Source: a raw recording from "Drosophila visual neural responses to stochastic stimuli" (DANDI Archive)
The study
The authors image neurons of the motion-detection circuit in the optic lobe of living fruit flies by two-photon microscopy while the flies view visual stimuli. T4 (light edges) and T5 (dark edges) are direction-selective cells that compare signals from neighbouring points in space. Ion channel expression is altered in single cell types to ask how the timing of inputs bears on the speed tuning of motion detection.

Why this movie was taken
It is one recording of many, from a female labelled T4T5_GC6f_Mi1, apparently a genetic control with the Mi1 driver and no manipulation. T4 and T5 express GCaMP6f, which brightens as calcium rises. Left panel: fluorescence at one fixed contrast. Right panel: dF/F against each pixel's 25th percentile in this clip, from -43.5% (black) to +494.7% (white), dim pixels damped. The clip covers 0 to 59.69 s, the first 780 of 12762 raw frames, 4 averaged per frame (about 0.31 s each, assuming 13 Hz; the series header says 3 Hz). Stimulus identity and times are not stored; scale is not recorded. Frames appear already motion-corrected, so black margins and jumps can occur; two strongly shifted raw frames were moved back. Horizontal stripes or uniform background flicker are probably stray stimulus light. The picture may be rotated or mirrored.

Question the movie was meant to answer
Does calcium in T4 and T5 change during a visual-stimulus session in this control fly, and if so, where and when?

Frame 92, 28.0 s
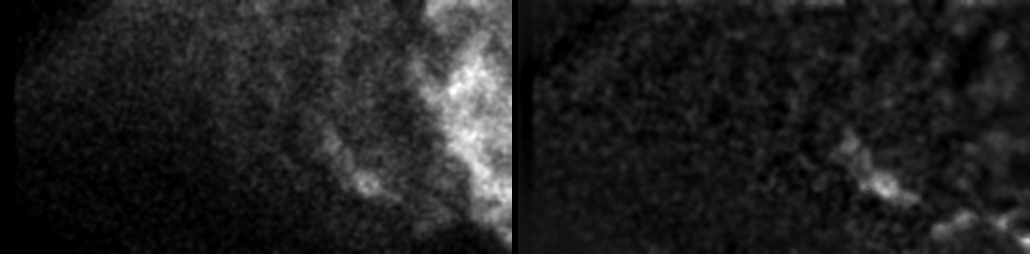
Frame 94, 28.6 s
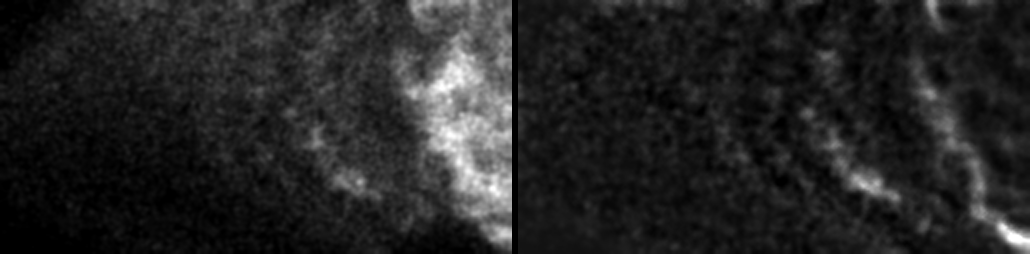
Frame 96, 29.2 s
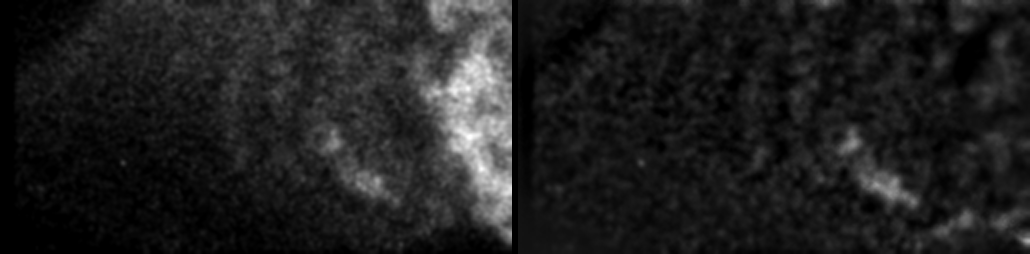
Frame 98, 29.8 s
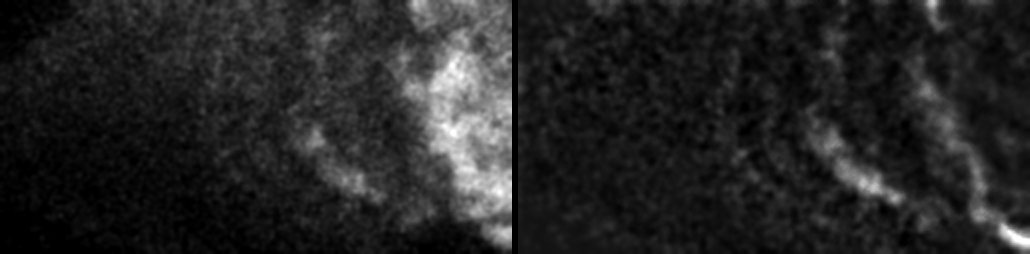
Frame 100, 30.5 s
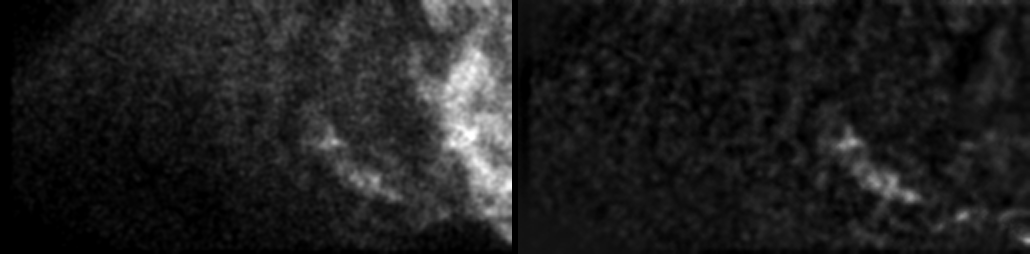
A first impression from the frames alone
One T4/T5 strip holds raised calcium for about 5 s in two separate dark phases. Seen: the same strip is active from about 26.8 to 32.3 s and again from about 51.1 to 56.6 s, with its main clump in the same lower part. The rest of the neuropil is quiet, and the background light is low. The strip moves with the brain and stays bright through several shifts, so a focus artefact is unlikely. Known: T4/T5 favour moving brightness changes, and a single GCaMP6f transient should decay faster than this. Inference: these cells receive lasting input after light falls, are released from inhibition, or see a slow stimulus too dim to show in the background. The dark opening of the clip lacks the response, so recent light history may matter.

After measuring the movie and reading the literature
A strip of fly motion neurons lingers in darkness
In one fly, a narrow strip in tissue labelled for motion-detecting neurons kept its calcium high for about five to six seconds in two of two dark periods that followed light, but none of five other recordings showed this in both periods, and the cause is untested.

The claim kept is narrow: in one fly, one strip held raised calcium in 2 of 2 dark phases that followed light. None of five other movies shows it in both. Alignment with the stimulus, more cycles, cell type and axial drift could not be tested, so the cause is inferred.

T4 and T5 neurons normally signal moving edges with brief calcium rises, and most of this neuropil does so, with a median width of 0.6 s. The strip doubled at 27.1-32.6 s and rose 80% at 51.4-57.2 s; at half-maximum the bouts last about 4.6 to 4.9 s. A mask from either bout alone finds the other, and a search blind to time and place ranks the two first and second.

In-plane movement does not explain it: the signal survives an 8.5 px shift, and frames at the same position outside the bouts lack it. Nor does processing. Four raw frames were averaged, far less than 19 output frames, and the left panel needs no baseline. The excerpt does limit the claim, since only 780 of 12762 raw frames were seen.

The stills could not show the timetable. Background light repeats every 24.3 s, and the six movies share it; I infer alternating light and dark edges. The strip rises as light reaches its floor, decays before light returns, and its two onsets are 24.6 s apart. The dark opening lacks the bout, though it begins slightly raised.

Several measurements go against a simple memory of darkness. The delay from the half-fall of light is 2.8 s in one cycle and 5.5 s in the other. Activity creeps down the strip in the second bout, not on balance in the first, which leaves room for slow or dim motion on the screen. A different spot in the same fly held calcium for about 5 s in the bright phase, once, so lasting signals are not confined to darkness. The other movies have lasting spots at other times. One CT1 control was raised in its first dark phase only. Imaging planes differ, and my test misses strips at 35% strength, so absence elsewhere is not firm.

The likeliest account is a lasting response to loss of light. Tm9 gives sustained OFF responses (PMC8371135). Against it, control T4/T5 terminals hardly responded to 5 s flashes in the nearest paper opened (PMC13211874). What is left as new is the strip's slow response in one unmanipulated fly. The source paper could not be opened; its abstract does not mention it.

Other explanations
1. Slow or dim motion still on the screen, such as the tail of a dark edge (about 28%). For: creep in bout 2, and stray light near its floor cannot exclude a dim pattern. Against: no net creep in bout 1; different places answer edges in the two cycles (x about 122, then 147), suggesting different directions, yet the strip answers both.
2. Internal state, self-motion feedback, or persistent activity in a labelled cell (about 13%). For: one fly, and a lasting spot also in the bright phase. Against: 2 of 2 cycles with onsets 24.6 s apart under a 24.3 s period. Behaviour is not recorded.
3. Focus, motion or registration artefact (about 3%). Against: same-pose frames lack it; survives position regression. Axial movement not measured.
4. Stray light, projection, averaging or display (about 1%). Stray light is lowest then. Averaging 4 raw frames (0.31 s) and 1 px smoothing cannot make an event of about 19 output frames; the left panel does not depend on the 25th percentile baseline. Excerpting could mislead about regularity: only 780 of 12762 raw frames are seen.

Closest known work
NEAREST: PMC13211874 (opened). Same: GCaMP6f in T4/T5 axon terminals, 5 s full-field flashes. Differs: its controls hardly responded to ON or OFF. Left as new: one strip in one unmanipulated fly with raised calcium for about 5-6 s in 2 of 2 dark phases after light.
PMC8371135 (opened): Tm9 calcium responses to OFF flashes are sustained, and Tm9 and T5 tuning are correlated. A possible source; the passages read describe no multi-second strip in T5.
PMC6917495 (opened): T5 recordings show plateau-like depolarisation to longer dark bar flashes, on a scale of about 160 ms, far shorter.
PMC8769539 (opened): T4/T5 terminals imaged with moving ON and OFF edges; passages read do not mention lasting dark activity.

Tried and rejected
In-plane brain motion: rejected. Stray light: rejected. A mask chosen to fit: rejected, each bout's mask finds the other bout. One slow indicator decay: rejected, most other responses have FWHM 0.6 s. My statement that nothing else lasted: withdrawn, a bright-phase spot held about 5 s.
The blind search in the other movies gave: none in rec_15982557 beyond 1 px and none in rec_15983111; lasting spots in rec_15983211 from the clip start to about 8 s and at 35.7-39.7 s; in rec_15982587 at 15.7-20 s; in rec_15983264 at 8.6-14.1 s and 57-61 s. None recurs in both dark phases, and none was checked for stray light or drift. A first autocorrelation scan returned NaN and was redone. Candidate drifts or noise in the other movies: a check.

